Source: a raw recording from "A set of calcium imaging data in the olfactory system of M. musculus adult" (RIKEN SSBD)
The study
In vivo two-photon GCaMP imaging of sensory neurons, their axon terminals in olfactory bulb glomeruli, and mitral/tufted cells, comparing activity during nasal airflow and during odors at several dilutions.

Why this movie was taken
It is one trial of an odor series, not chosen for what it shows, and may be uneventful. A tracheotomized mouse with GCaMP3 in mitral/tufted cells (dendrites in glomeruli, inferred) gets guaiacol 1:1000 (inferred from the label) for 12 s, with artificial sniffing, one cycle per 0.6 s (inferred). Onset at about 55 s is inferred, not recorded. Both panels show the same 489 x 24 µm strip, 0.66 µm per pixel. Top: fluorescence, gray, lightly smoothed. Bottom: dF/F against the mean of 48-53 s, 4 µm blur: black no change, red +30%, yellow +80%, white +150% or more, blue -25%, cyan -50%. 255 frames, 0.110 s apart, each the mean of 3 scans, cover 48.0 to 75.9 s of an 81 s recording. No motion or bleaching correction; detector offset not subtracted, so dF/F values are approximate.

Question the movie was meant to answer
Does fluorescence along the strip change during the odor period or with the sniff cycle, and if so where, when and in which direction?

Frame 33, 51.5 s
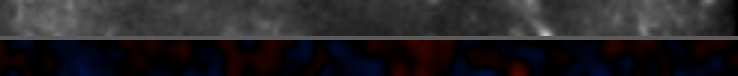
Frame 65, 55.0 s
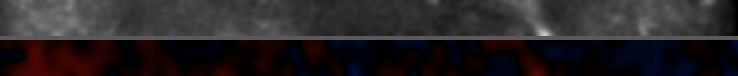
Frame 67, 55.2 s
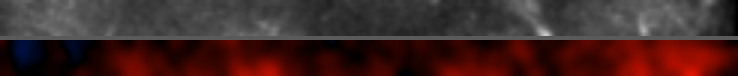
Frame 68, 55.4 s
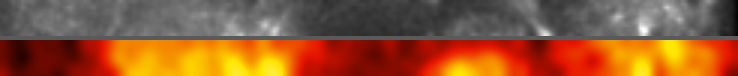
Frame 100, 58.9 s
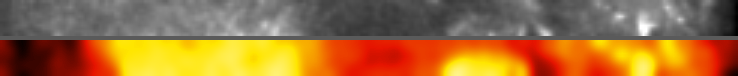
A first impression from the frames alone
The late persistent core covers the same span as a spontaneous bout before the odor. In the sheets, the isolated rise at 51.2 s extends over roughly 75-80 µm. The core still active at 74-75 s occupies nearly the same span, both ends agreeing to within several µm as I read the sheets. The extra strip that was active just after the odor and then faded lies outside the span of the early bout. Inference: one unit, probably a single glomerulus's tufts with intrinsic or recurrent bursting, produces both the pre-odor bout and the odor-triggered lasting state. The retreating strip would then belong to other dendrites, or to an overlapping neighbour with a decay lasting seconds. Only one clear pre-odor bout supports the match.

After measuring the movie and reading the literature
Same bulb patch active before and after odor
In all four trials of one odor in one mouse bulb field, a patch about 70 micrometres wide, probably one glomerulus, fluctuates within nearly the same borders before the odor and for seconds after it, while a bordering strip that stays lit after the odor and then fades follows the neighbouring patch more than this one.

The olfactory bulb is tiled by glomeruli, where dendrites of mitral and tufted cells meet the axons of one receptor type (established). The strip shows several bright sniff-locked territories and a dim zone that behaves differently. The first reader proposed that a brief rise there before odor and the lasting activity after odor come from one unit. Which cells are involved, and why they burst, cannot be tested here.

The borders do match. In the main movie the rise spans 216-281 um at half-maximum and the late core 212-281 um, narrower than the reader's estimate. Because one bout is little evidence, I mapped pre- and post-odor fluctuations in all four trials using seeds at opposite ends of the core. The right border agreed within 6 um in 8 of 8 comparisons. The left agreed within 4 um in 6 of 8, and missed by 10 and 18 um in one comparison each of files 14 and 11. Leaving the bout out changes nothing in file 13, seeds placed elsewhere give other spans, and tissue shift is at most 0.4 um. Averaging and blur therefore do not explain the match.

The core is weakly sniff-locked: 1-7% of its power lies in that band after odor, against 88-94% in the widest territory. It is not unique: the left-end patch also fluctuates independently, and by more. One unit, probably one glomerulus, remains the natural reading.

The strip beside the core is lit after odor in 4 of 4 trials, and the active zone's left edge moves from 190-195 um to mostly 209-217 um. In two trials it fades nearly in place; in files 13 and 14 it fades later toward the core, so a moving edge is not excluded. It follows the widest territory more than the core in 11 of 12 trial-periods. File 11 after odor goes the other way, and slow fluctuations during odor link strip and core at 0.50-0.59 in three trials. The reader's refutation test, strip clustering with the core before odor, thus fails to refute, but not cleanly: strip-seeded maps reach into the core in 2 of 4 trials. I put 0.65 on the strip belonging to the widest territory or a unit sharing its input.

Shared borders between spontaneous and evoked activity are expected from glomerular organisation. The nearest paper opened reports glomerulus-specific spontaneous activity in the accessory bulb; basal activity maps in the main bulb and slice bursting point the same way. What is left as new is this before-and-after match in one field, one odor, four trials. The likely source paper could not be read.

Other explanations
(a) Border match produced by shared seed or 4 um blur. Against: disjoint seeds, seeds elsewhere, raw gray. About 3%.
(b) Motion or focus change. For: movie uncorrected. Against: shift at most 0.4 um, right border steady; slow axial drift not excluded. About 3%.
(c) Strip, explanations summing to 100%: margin of the widest territory 35%; separate small unit sharing its sniff-driven input 30%; part of the core unit that switches off first 20%; mixture through out-of-focus light or overlapping dendrites 15%. For the separate unit: its post-odor level is sharply above the adjoining 175-183 um, and NMF gives a component peaking near 200 um, though the fit still improves with a fourth component. For the core: points listed above, and file 11 after odor.
(d) Moving edge rather than fading in place. For: half-time later toward the core in files 13 and 14. Against: flat in files 15 and 11. Left open; about 35%.
(e) Slow calcium or indicator clearance rather than spiking in the strip. Untestable here; about 40%.
(f) Core is two units acting together. Against: ends correlate 0.70-0.94 in every period and trial. About 8%.

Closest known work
Nearest: PMC7244196 (opened in passages): in vivo calcium imaging of mitral-cell dendrites in the accessory bulb shows glomerulus-specific synchronized spontaneous activity. Same: spontaneous activity organised by glomerulus. Differs: accessory bulb, infra-slow rhythm; no before/after-odor border comparison in the passages read.
PMC13116878 (opened in passages): basal calcium activity is glomerulus-specific with ongoing fluctuations in active glomeruli, awake mice. Differs: mixed cell types; no after-odor comparison in the passages read.
PMC5776129 (opened in passages): slice recordings of rhythmic bursting in external tufted cells and long-lasting depolarizations in mitral cells with intact apical dendrites. Possible mechanism only.
PMC8059884 (opened in passages): some odor-evoked glutamate signals return slowly to baseline after offset. Resembles the strip's slow fall.
PMC4254087 (opened in passages): rat mitral cells burst for over 100 s, asynchronously between neighbours. Different scale.
Cited leads not read: Matsumoto 2009; Schoppa and Westbrook 2001. Patterson 2013 and Hayar 2005 are not in the open collection.
Left as new: the before-and-after-odor border match in a main-bulb M/T strip, in one field and one odor, an expected consequence of glomerular organisation.

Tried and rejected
Withdrawn from the first version: that the core flickers alone. The left-end patch at 10-60 um varies more beyond its surround than the core in 4 of 4 trials (SD 0.020-0.031 against 0.014-0.026) and also has little sniff rhythm after odor (0.09-0.45). Also withdrawn: that the strip certainly fades in place, and that pairs across the left border do not co-vary (they do weakly, 0.05-0.39).
First colour table too coarse; refitted. Core minus two neighbours hid the bout (z 2.7); regression used instead. Exponential fits often hit their bounds; time constants not used. Pre/post 2D map overlap (0.83-0.96) shares a seed and is replaced by the disjoint-seed test. Core in file 14 has 0.50 sniff power pre-odor with its peak at 1.7 Hz, so it is not free of sniff drive.
Processing: each frame is the mean of 3 scans, which could hide events shorter than about 0.1 s but not create borders; the dF/F baseline (48-53 s) includes the bout in file 13, which shifts levels slightly. The excerpt ends at 75.9 s, so the end of the after-activity is unseen.

